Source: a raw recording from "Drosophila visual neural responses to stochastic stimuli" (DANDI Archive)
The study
The authors alter ion channel expression in single cell types of the fly motion-detection circuit and image neurons in living Drosophila viewing visual stimuli, to ask how input timing sets speed tuning. T4 (light edges) and T5 (dark edges) are direction-selective cells.

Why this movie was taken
Going by its label, this female is a genetic control carrying a cac (calcium channel cacophony) RNAi transgene with no target cell type, for comparison with flies in which a cell type such as CT1 is targeted. T4 and T5 in the optic lobe express GCaMP6f (brighter when calcium rises; 930 nm excitation). Left: fluorescence. Right: dF/F against each pixel's 25th percentile in this clip, -38.8% (black) to +406.3% (white), dim pixels damped. The clip is raw frames 1-780 of 12762, 4 averaged per frame (about 0.31 s), 0 to 59.69 s, assuming 13 Hz (a series header says 3 Hz). Smoothed by 1 px; contrast fixed. Frames appear already motion-corrected, so black margins and jumps may remain. Sine-wave gratings were among the session's stimuli, but what was shown in this clip, and when, is not stored. Horizontal stripes or uniform flicker are probably stray stimulus light. Scale not recorded; no structures labelled. The clip was not chosen for its content and may be uneventful.

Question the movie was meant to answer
Does calcium in the T4 and T5 neurons of this control fly change during the visual session, and if so where and when?

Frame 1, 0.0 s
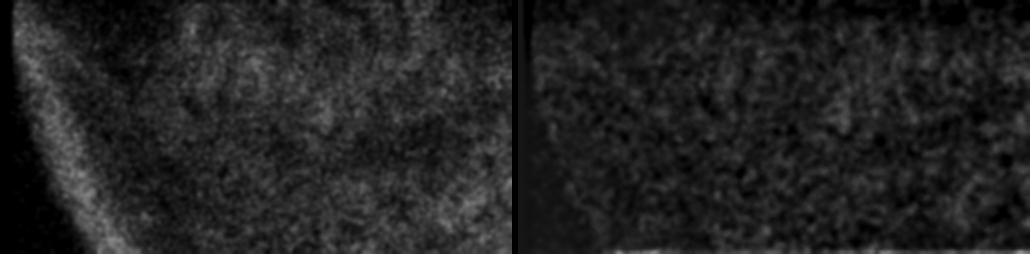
T4 and T5 neurons are where direction selectivity first emerges in the fly's motion pathway, and here they appear to be near rest. From other work, T4 dendrites in the medulla respond to moving light edges and T5 dendrites in the lobula to moving dark edges. Each compares inputs from neighbouring points in visual space that arrive with different delays, and both send axons to the four lobula plate layers, one per preferred direction. Depolarisation opens voltage-gated calcium channels, and GCaMP6f reports the calcium that enters, lagging the voltage. Cacophony is the pore-forming subunit of one such channel; because the RNAi transgene has no driver targeting it here, T4 and T5 and their inputs, including CT1, should work normally, giving the baseline for judging altered input timing.

At this moment GCaMP6f is dim and diffuse across the tissue, as expected of densely packed, fine processes with low resting calcium. A brighter band follows the curved tissue margin; it could be labelled neurites or an autofluorescent sheath, and its flat dF/F shows no calcium rise. Elsewhere dF/F is only fine grain, including the enlarged region, so no group of terminals is clearly active. Whether a grating is on is unknown; direction-selective cells would stay quiet without preferred motion.

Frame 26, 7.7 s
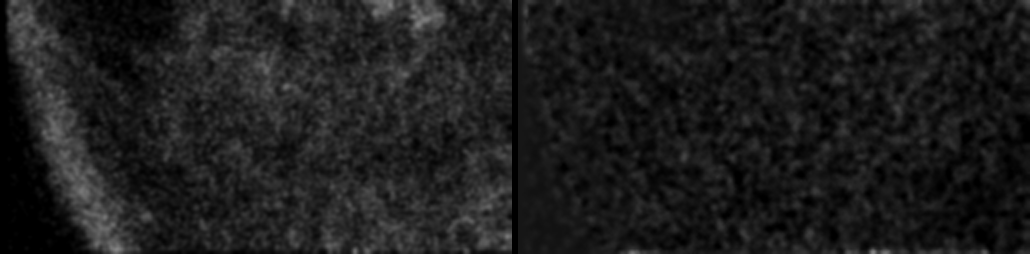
T4 and T5 neurons stay close to rest, with no group of dendrites or terminals showing a clear calcium rise. dF/F is slightly higher in the first second or two, most noticeably in the tissue far from the curved margin, then settles to a lower, even grain by about 4 s and stays there. This small, diffuse decline could be GCaMP6f signal decaying after weak activity before or at the start of the clip, but early bleaching, a slight focus change or fading stray light would look much the same. A driven response should instead concentrate in particular layers or patches of terminals.

The bright clumps now at the tissue edge opposite the lower end of the margin band, absent at first, are probably labelled processes brought into view by a small tissue shift: they appear by 1.2 s, persist, and have flat dF/F. They probably contain more indicator or have a higher resting signal, rather than being newly active. The quiet does not show whether a grating was on.

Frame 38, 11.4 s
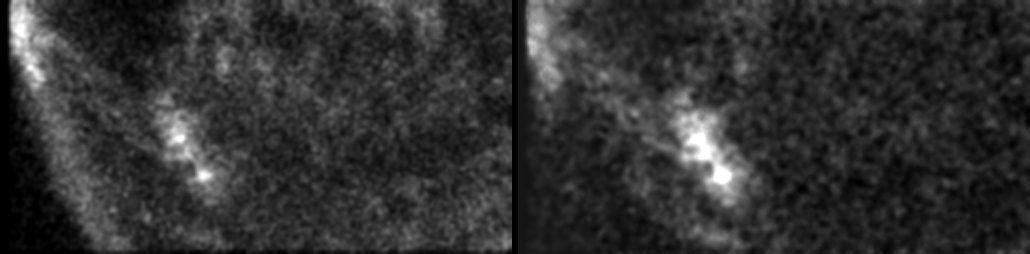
T4 and T5 neurons have left rest: GCaMP6f reports local calcium rises that appear at successive places, ending in a strong one. Weak patches lift from about 8.3 to 9.5 s in the tissue far from the curved margin, then fade as others appear nearer the middle at 10.2 s. A faint patch at 10.8 s precedes a bright, elongated cluster by 11.4 s, with dF/F near the top of the scale. The tissue outline barely moves, so a shift is unlikely to explain this.

Because neighbouring T4/T5 cells view neighbouring points in space, this rough progression could be an edge or object crossing the visual field and depolarising cells in turn; unrelated responses are also possible. The clustered bright spots probably are terminals or dendrites with calcium channels opening. A fine process toward the margin and the margin's upper part also brighten, so that part of the band probably contains responsive neurites, not merely the autofluorescent sheath considered earlier.

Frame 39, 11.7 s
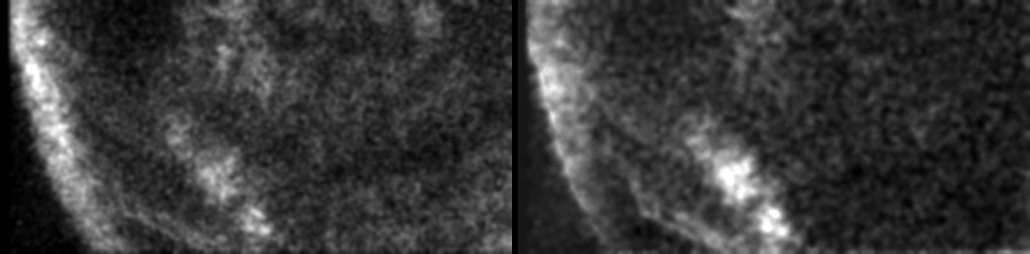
T4 and T5 activity is travelling through the tissue: within about 0.3 s calcium falls at the upper end of the elongated cluster, stays high in its middle and rises at a new spot beyond its lower end. The margin band keeps its outline while its brightest stretch extends down the curve in parallel. The fine process toward the upper margin fades, and another, nearer the lower margin, brightens. A shift of the whole tissue would not produce this, so successive neurites are probably being recruited.

The matched order strengthens the earlier idea of an edge or grating bar sweeping across a retinotopic array and depolarising neighbouring columns in turn. The margin and inner cluster may be compartments of the same cells, such as dendrites and axon terminals, joined by the lit processes, but the frames cannot identify them. The quick fall suggests brief drive followed by calcium clearance. A weaker patch also rises near the upper middle, so activity is not confined to one track.

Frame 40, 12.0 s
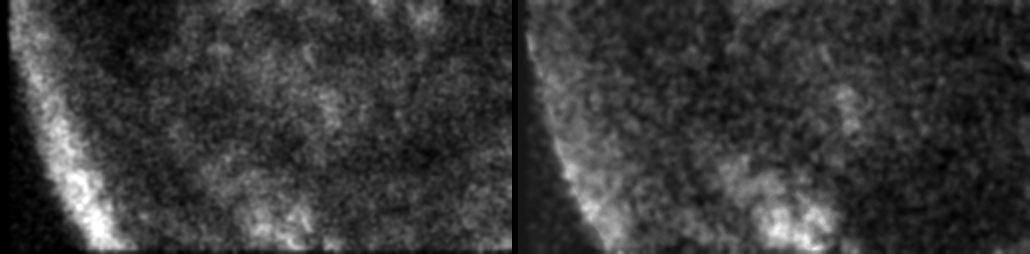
T4 and T5 activity has moved on another step, with drive ending in one set of neurites as it reaches the next. In the inner cluster, GCaMP6f drops from near the top of the dF/F scale to a moderate glow in the middle, while the lower end stays active and broadens into neighbouring bright spots. The residual glow probably reflects calcium being pumped out and the indicator unbinding, both slower than the voltage change. The margin band's brightest stretch has slid to its lower end, its upper part has dimmed, and the fine process between band and cluster has faded.

Deeper in the tissue, the weak upper-middle patch has faded and another has risen further along, roughly parallel to the main track. Three places thus shift the same way together, which favours one moving stimulus mapped retinotopically in several compartments or layers over unrelated responses, though the deeper patch is faint. Direction preference cannot be read from one sweep.

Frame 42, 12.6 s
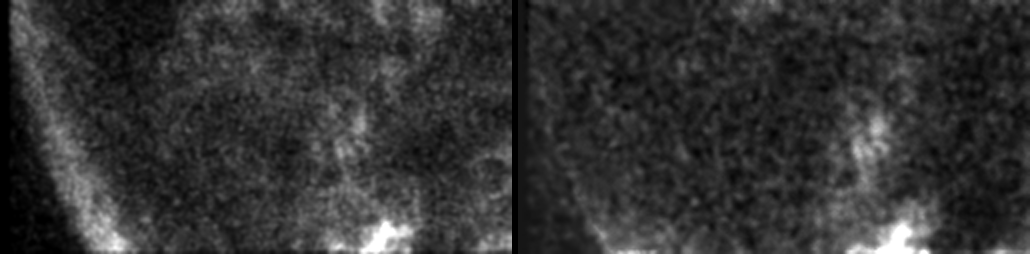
T4 and T5 activity takes another step along its tracks, and the deeper neurites now respond strongly. The deep patch that was faint at 12.0 s flares by 12.3 s into a cluster of separate bright spots, probably neighbouring boutons or dendritic tufts, and at 12.6 s is past its peak but still clearly active, at a little over half its peak dF/F, with a weak trail pointing toward the main track. This strengthens the case that the deeper patch was a real response. A rise and partial fall within about 0.6 s suggests that its cells were depolarised only briefly and are now clearing their calcium.

The inner cluster decays as calcium rises beyond its lower end, first in separate spots and then farther along in a nearly saturated group at the field edge, where its full extent is cut off. The margin band falls back toward baseline except at its lower tip but stays visible, consistent with high resting indicator signal. Recruitment ahead and decay behind still favour a retinotopic sweep; what drove it remains unknown.

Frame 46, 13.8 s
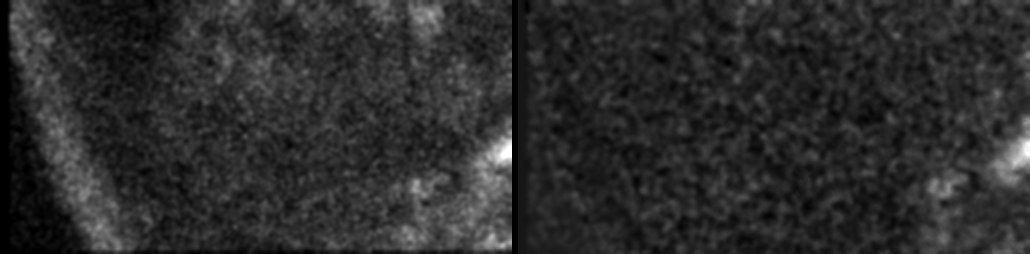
T4 and T5 activity turns a corner here: instead of leaving the field, calcium rises along a slanting strip of neurites away from the margin band. The inner cluster is close to baseline by 12.9 s as the group beyond its lower end shifts along this path. By 13.2 s it has stretched into a thin, beaded streak, probably neighbouring boutons or dendritic tufts in one layer. The streak fades to about half by 13.5 s while neurites at the field edge, already rising at 13.2 s, climb steadily to a strong response at 13.8 s, cut off by the edge, with a smaller patch behind it.

This unbroken handover fits one sweep across retinotopically arranged columns, perhaps following a curved layer, better than two separate responses; only the lagging patch sits outside the order. The margin band is now back near rest though still visible, so its activity has either ended or passed beyond the field. Decay of each site within two or three frames again points to brief drive and fairly rapid calcium clearance.

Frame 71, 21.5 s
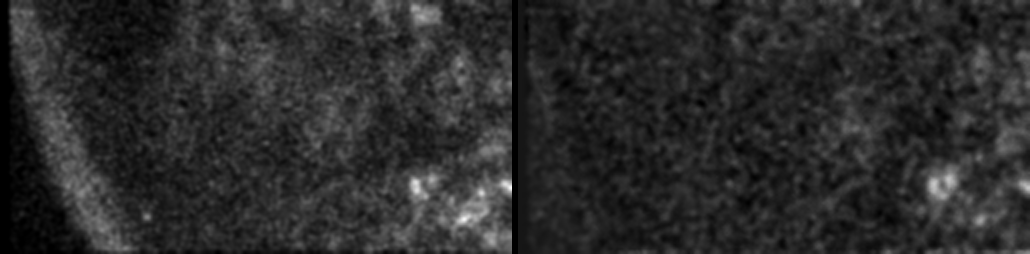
T4 and T5 neurons answer in scattered bouts after the sweep rather than falling silent, and some neurites now stay active for seconds. The strong response at the field edge decays by 15.1 s. From about 15.4 s calcium climbs in a diffuse patch deeper in the tissue, which resolves into bright spots by 17.5 s and stays moderately raised to about 20 s. Smaller groups become active below it and toward the far edge, where two groups of short, oblique processes stand out at 19.1–19.4 s. Several places overlap in time without an order, so a lasting or wider stimulus, or independent activity, explains this better than one continuing sweep.

At 20.3 s most of this has dimmed to a weak remnant of the deep patch; the tissue also shifts slightly, but the dimming is already under way before it. At 21.5 s paired spots brighten strongly where the lagging patch lay at 13.8 s, suggesting the same neurites are active again, and dF/F begins to rise in the clumps beyond them too. The margin band shows no clear response. Sites that cleared their calcium within a second during the sweep should not glow this long from one brief event, so the longer bouts probably reflect continued or repeated input.

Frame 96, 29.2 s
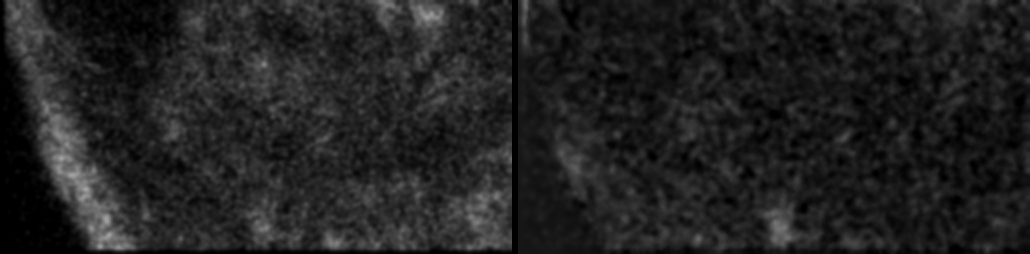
T4 and T5 neurons carry a second ordered sweep along the inner track, this time almost without the margin band. Calcium rises at the upper end of the track from 22.8 s, draws out a thin, continuous process by 23.7 s, passes to the lower end at 24.0 s and the stretch beyond it at 24.3 s, and reaches the slanting strip at the far edge at 24.9–25.2 s. A weaker response follows the same order in the upper middle. This is the route and order of 11.1–13.8 s, and it takes about as long, so a similar motion probably crossed the same retinotopic map. The band, which rose by 150–250% then, now changes by 40% at most. In other work T4 dendrites form a sheet in medulla layer M10, whereas T5 dendrites lie in the lobula (PMC6797552). If the band is that sheet, the first sweep may have driven T4, and this one mainly T5, as light and dark edges would.

The paired spots near the far edge and the clumps beyond them are already active from 21.5 s, before this front arrives, and stay so until about 26 s. They probably receive sustained or repeated input. A far-edge group lights briefly again at 27.7–28.0 s. At 28.0 s a fine process and the middle of the band brighten, and by 29.2 s this weaker band response lies lower, beside a small lower patch.

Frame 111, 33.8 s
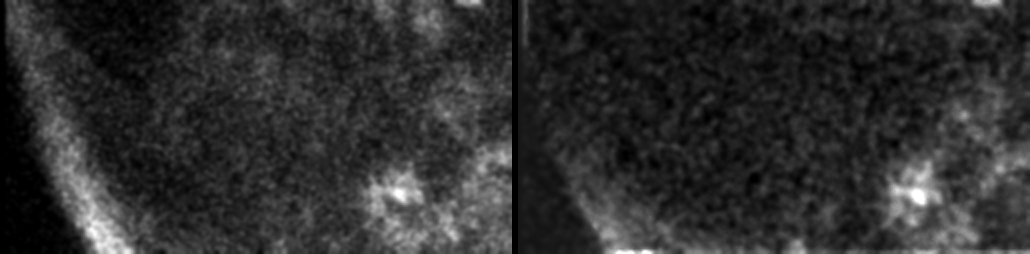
T4 and T5 neurons go through a near-complete lull, then respond strongly again from the far edge inward. Before the lull, calcium lingers in the margin band: the weak rise that was at its middle at 28.0 s settles in its lower half at 29.5–30.8 s, at about half above rest, and fades by 32 s. So diffuse and slow a response differs from the fast front at 11.4–12.3 s and could reflect weak or slow drive to the neurites there. A small lower patch and a brief upper-middle response at 30.8 s fade with it, and by 32.3 s GCaMP6f is close to baseline apart from a faint rise at the far edge.

Recruitment restarts at the field edge at 32.9 s and spreads to several far-edge places by 33.5 s. At 33.8 s an intense cluster with short branching arms lights up farther into the tissue. The order is roughly opposite to the end of the earlier sweeps, as motion in another direction would give, although two steps cannot prove it. The lower end of the margin band also rises from 33.5 s, with fine neurites leading inward from its base. A slight tissue shift at 33.8 s affects the thin bright rim and the new clump at the upper edge, but the band's signal rises before it and over a broad area, so its neurites are probably responding too.

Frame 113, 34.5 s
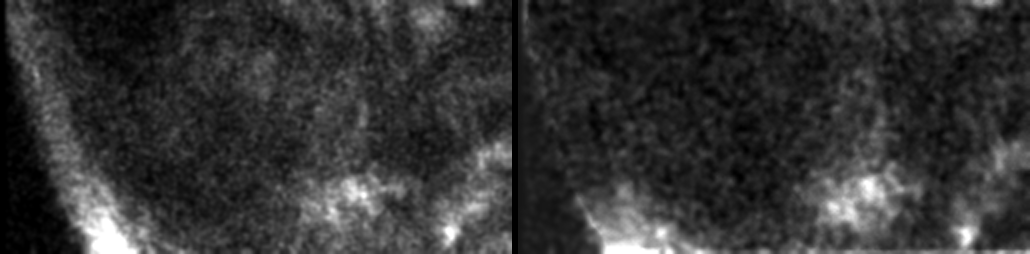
T4 and T5 activity keeps travelling inward, toward the margin band, with new neurites recruited ahead while those behind fall quiet. At 34.2 s GCaMP6f flares in several spots on the margin side of the first cluster, whose original spot is still bright. By 34.5 s that spot has faded to a dim branched trace, and activity is broader, weaker and farther inward. This supports the tentative inward progression noted at 33.8 s, and its direction is roughly opposite to the first sweep here. Motion reversed across the same retinotopic array is a plausible cause, though different cells may be responding.

At 34.5 s calcium in the lower margin band, raised since 33.5 s, climbs to about three times rest and takes in adjoining neurites; the thin bright rim may be a slight shift, but the wider patch is a true response. A faint process extends upward from the inner cluster. Near the far edge, a separate spot that appeared at 34.2 s persists beside an active strip, so not all activity follows one front.

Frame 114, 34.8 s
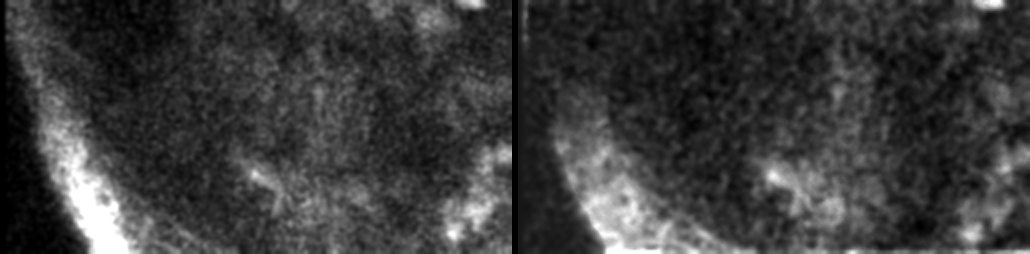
T4 and T5 activity advances another step inward while the margin band is recruited strongly. The inner cluster, bright at 34.5 s, has dropped to a diffuse glow. On its margin side, GCaMP6f now picks out a small forked process with a bright tip, perhaps a branching terminal or dendrite of one or a few cells.

In the margin band, calcium has spread from the lower end up to about mid-height, and fine neurites leading inward from its base are lit. The band's outer outline stays nearly in place while its brightness and dF/F rise over a broad area, so the wider patch at 34.5 s was most likely a true response, although the field-edge rim and upper clump may still reflect slight tissue movement.

In the first sweep, the band and inner cluster both progressed downward. Now both run the opposite way, which strengthens the case for reversed motion across the same retinotopic map, perhaps through cells with a different preferred direction. The far-edge strip remains active, apparently outside this front.

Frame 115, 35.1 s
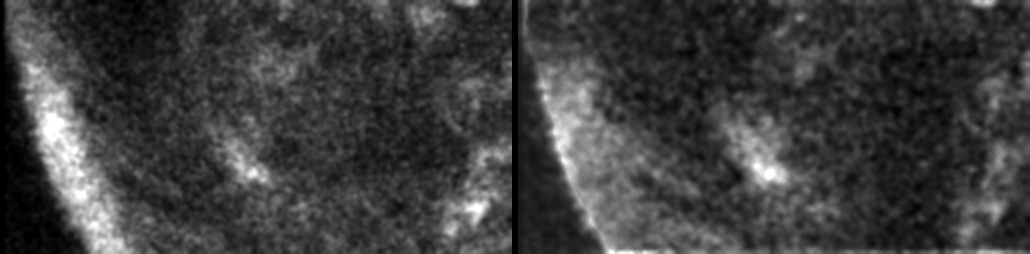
T4 and T5 activity takes another step back up both tracks. In the margin band, calcium falls at the lower end and the fine neurites leading inward from it fade, while the brightest stretch climbs to about mid-height and dF/F rises farther up. The thin, very bright outer rim in dF/F probably includes a slight outward tissue shift, but a shift alone would not dim the lower end while brightening higher neurites.

In the inner cluster, the diffuse glow left behind has nearly gone. The forked process gives way to a stronger, elongated group of spots reaching upward, so more neighbouring neurites are probably being depolarised. A faint patch also rises in the upper middle, close to where the deeper track ran in the first sweep.

Recruitment ahead and decay behind now repeat in both compartments, further supporting reversed motion across one retinotopic map, although the stimulus is unknown. The far-edge strip weakens but persists, still apart from this front.

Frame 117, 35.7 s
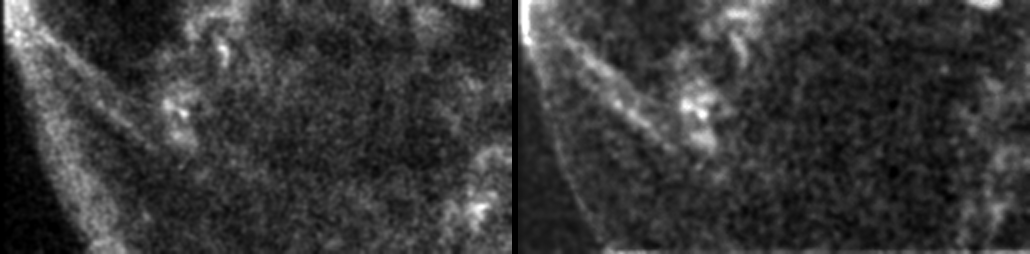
T4 and T5 activity reaches the upper end of its tracks, and calcium now rises along neurites linking two of them. In the margin band, the mid-height response at 35.1 s drops to about half by 35.4 s as the front passes into the upper third, and to about a quarter by 35.7 s, leaving the upper tip brightest against the field edge. The inner cluster hands over to a near-saturated, hooked group higher up at 35.4 s, with a faint arc of decaying calcium behind it. By 35.7 s this group has dimmed into separate spots, probably boutons or dendritic tufts, while the deeper upper-middle patch has moved upward and sharpened into short, curved processes.

A beaded process from the upper band toward the inner cluster is visible at 35.4 s and stronger at 35.7 s. A similar link lit early in the first sweep; its return late in this one fits a reversed sweep. It also supports the idea that band and cluster are compartments of the same cells, perhaps dendrites and terminals joined by axons: in other work each T4 cell's axon runs back from its dendrite in medulla layer M10, through the chiasm, to one lobula plate layer (PMC6797552). Continuity is unproven here. The far-edge group stays active independently.

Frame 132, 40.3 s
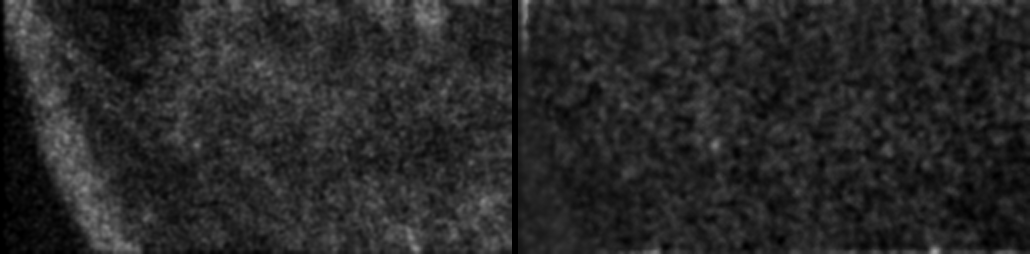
T4 and T5 neurons come off the reversed sweep within about a second, while the far-edge group takes seconds longer to fall quiet. By 36.3 s calcium in the inner cluster, the beaded link and the upper margin band has dropped together to about a quarter to a third of its peak, and it is close to rest by 36.9 s apart from a weak upper-middle trace. This shared decline suggests that drive stopped or moved past the field, and it fits the idea that the compartments belong to the same cells. The margin band remains visible with little dF/F, again pointing to high resting signal. Its thin outer rim of dF/F has gone as the band sits slightly farther inward, supporting a tissue shift as the rim's cause.

The far-edge neurites stay active in changing spots through 38.2 s, and a short process beside them, also lit by then, fades after 38.8 s. By 40.3 s little clear activity remains. Because sites within the sweeps lost most of their signal within about 0.6–0.9 s, this longer bout probably reflects continued or repeated input. Its source is unknown.

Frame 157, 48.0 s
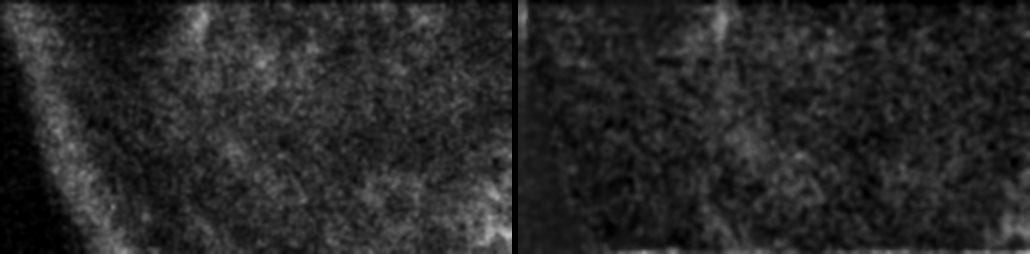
T4 and T5 neurons stay almost quiet for about five seconds, then carry another ordered sweep from the far edge inward. Only a faint deep patch at 42–44 s and a thin process near the margin at 44.6 s interrupt the lull. At 45.8 s calcium is high in two far-edge groups. The stronger, lower one hands over along an oblique, branched strip at 46.2–46.5 s to clusters nearer the inner track at 46.8–47.1 s, and then to the track itself at 47.4 s. At 47.7 s a thin line of neurites is lit up toward its upper end. A weaker, parallel response moves the same way in the upper tissue. By 48.0 s the front has decayed to a weak trace, with a process at the upper tissue edge still lit and the far-edge corner still active.

The order and the roughly two seconds it takes match the sweep of 33–36 s, so the same direction of motion is likely. The margin band, however, stays at rest, as it nearly did in the sweep of 23–25 s, although the inner track is recruited. A stimulus in the wrong part of visual space would not explain that. A better guess is that the terminals on the track are now driven by cells whose dendrites lie elsewhere, such as T5, while T4 dendrites in the band stay silent, as a moving dark edge would cause.

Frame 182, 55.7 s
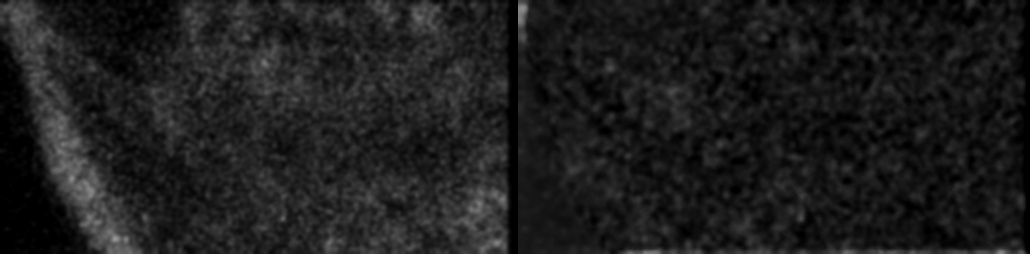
T4 and T5 neurons wind down from the sweep into scattered, weakening activity and then near-rest. A weak trace lingers along the inner track to about 49 s, and small calcium rises remain in separate patches deeper in the tissue at 49.2 s; by 50.5 s they are gone. The margin band never joins in. Because the track responded in order at 46–48 s, that silence says which neurites took part, not that the drive was weak.

The far-edge neurites again outlast the rest: they fall to a low at about 48.6 s, respond afresh from 49.2 to 50.5 s with fine processes standing out, and fade by 51.4 s. A compact cluster there lights briefly at 52.3 s and again at 53.2–53.5 s before returning to baseline. These separate rises suggest renewed input rather than one slowly clearing transient. The upper-edge process stays bright until 49.2 s and then fades; calcium or the slight tissue shift that begins at 48.3 s could explain it. By 55.7 s only a doubtful, diffuse inner patch remains.

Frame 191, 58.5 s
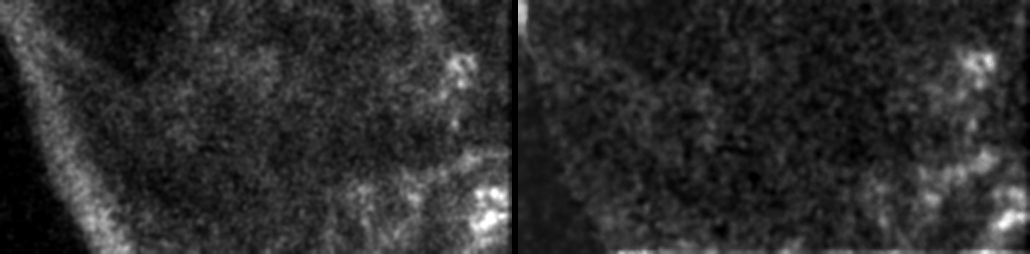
T4 and T5 neurons go from near-rest to a new response that starts at the far edge and spreads, while the first neurites stay active. The doubtful inner patch of 55.7 s is gone by 56.0 s, and GCaMP6f stays near baseline through 56.6 s. Calcium starts to rise at 56.9 s in a tight group of spots in the lower far-edge corner, probably boutons or dendritic tufts, and is high there by 57.2 s. A thin oblique process and a faint patch on its margin side follow at 57.5 s, then a separate compact cluster higher up at 57.8 s. By 58.5 s that cluster and a beaded oblique strip are strong.

The corner group stays bright for over a second, so this is less a passing front than growing recruitment with continued drive, perhaps from a wider or slower stimulus or one moving along another axis. Starting at the far edge matches the onset of the two inward sweeps. The margin band now joins in weakly: its lower end rises by about half at 58.2 s and its upper end follows at 58.5 s, with a faint inner haze. The band's total signal increases, so a sideways shift of the tissue is not enough to explain this.

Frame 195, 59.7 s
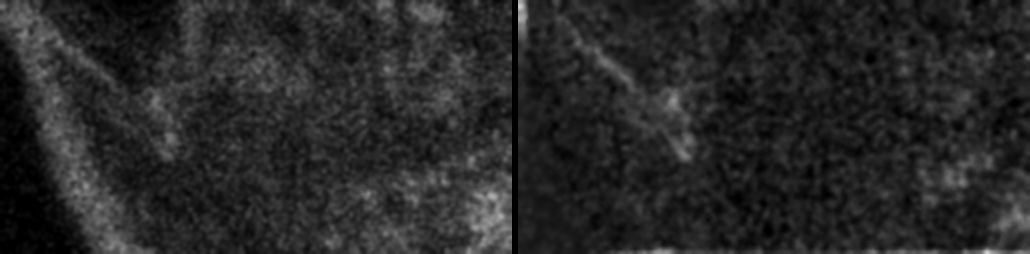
T4 and T5 neurons at the far edge lose their drive while activity appears nearer the margin. GCaMP6f in the compact upper cluster falls unevenly to a weak remnant by 59.7 s; the oblique strip and corner group dim but remain detectable. The growing recruitment of 58.5 s has therefore ended, probably as input fell and calcium was cleared.

The upper margin band roughly doubles its signal at 58.8–59.1 s, then fades. Its lower end had risen first, at 58.2 s, and its middle only slightly, so activity ran up the band as it did at 34–36 s, but more weakly and with less of a clear front. A diffuse patch rises in the upper middle at the same time and fades by 59.4 s, and a process leading inward from the upper band lights from 58.8 s. At 59.7 s that process stands out with a forked group at its inner end, near the inner track. Process and endings brighten together, so calcium in connected neurites is likely, perhaps the axons and terminals of cells whose dendrites in the band responded just before. Across the clip, this control's T4/T5 calcium changes in local bouts and in repeated ordered sweeps, whose stimuli are unknown.

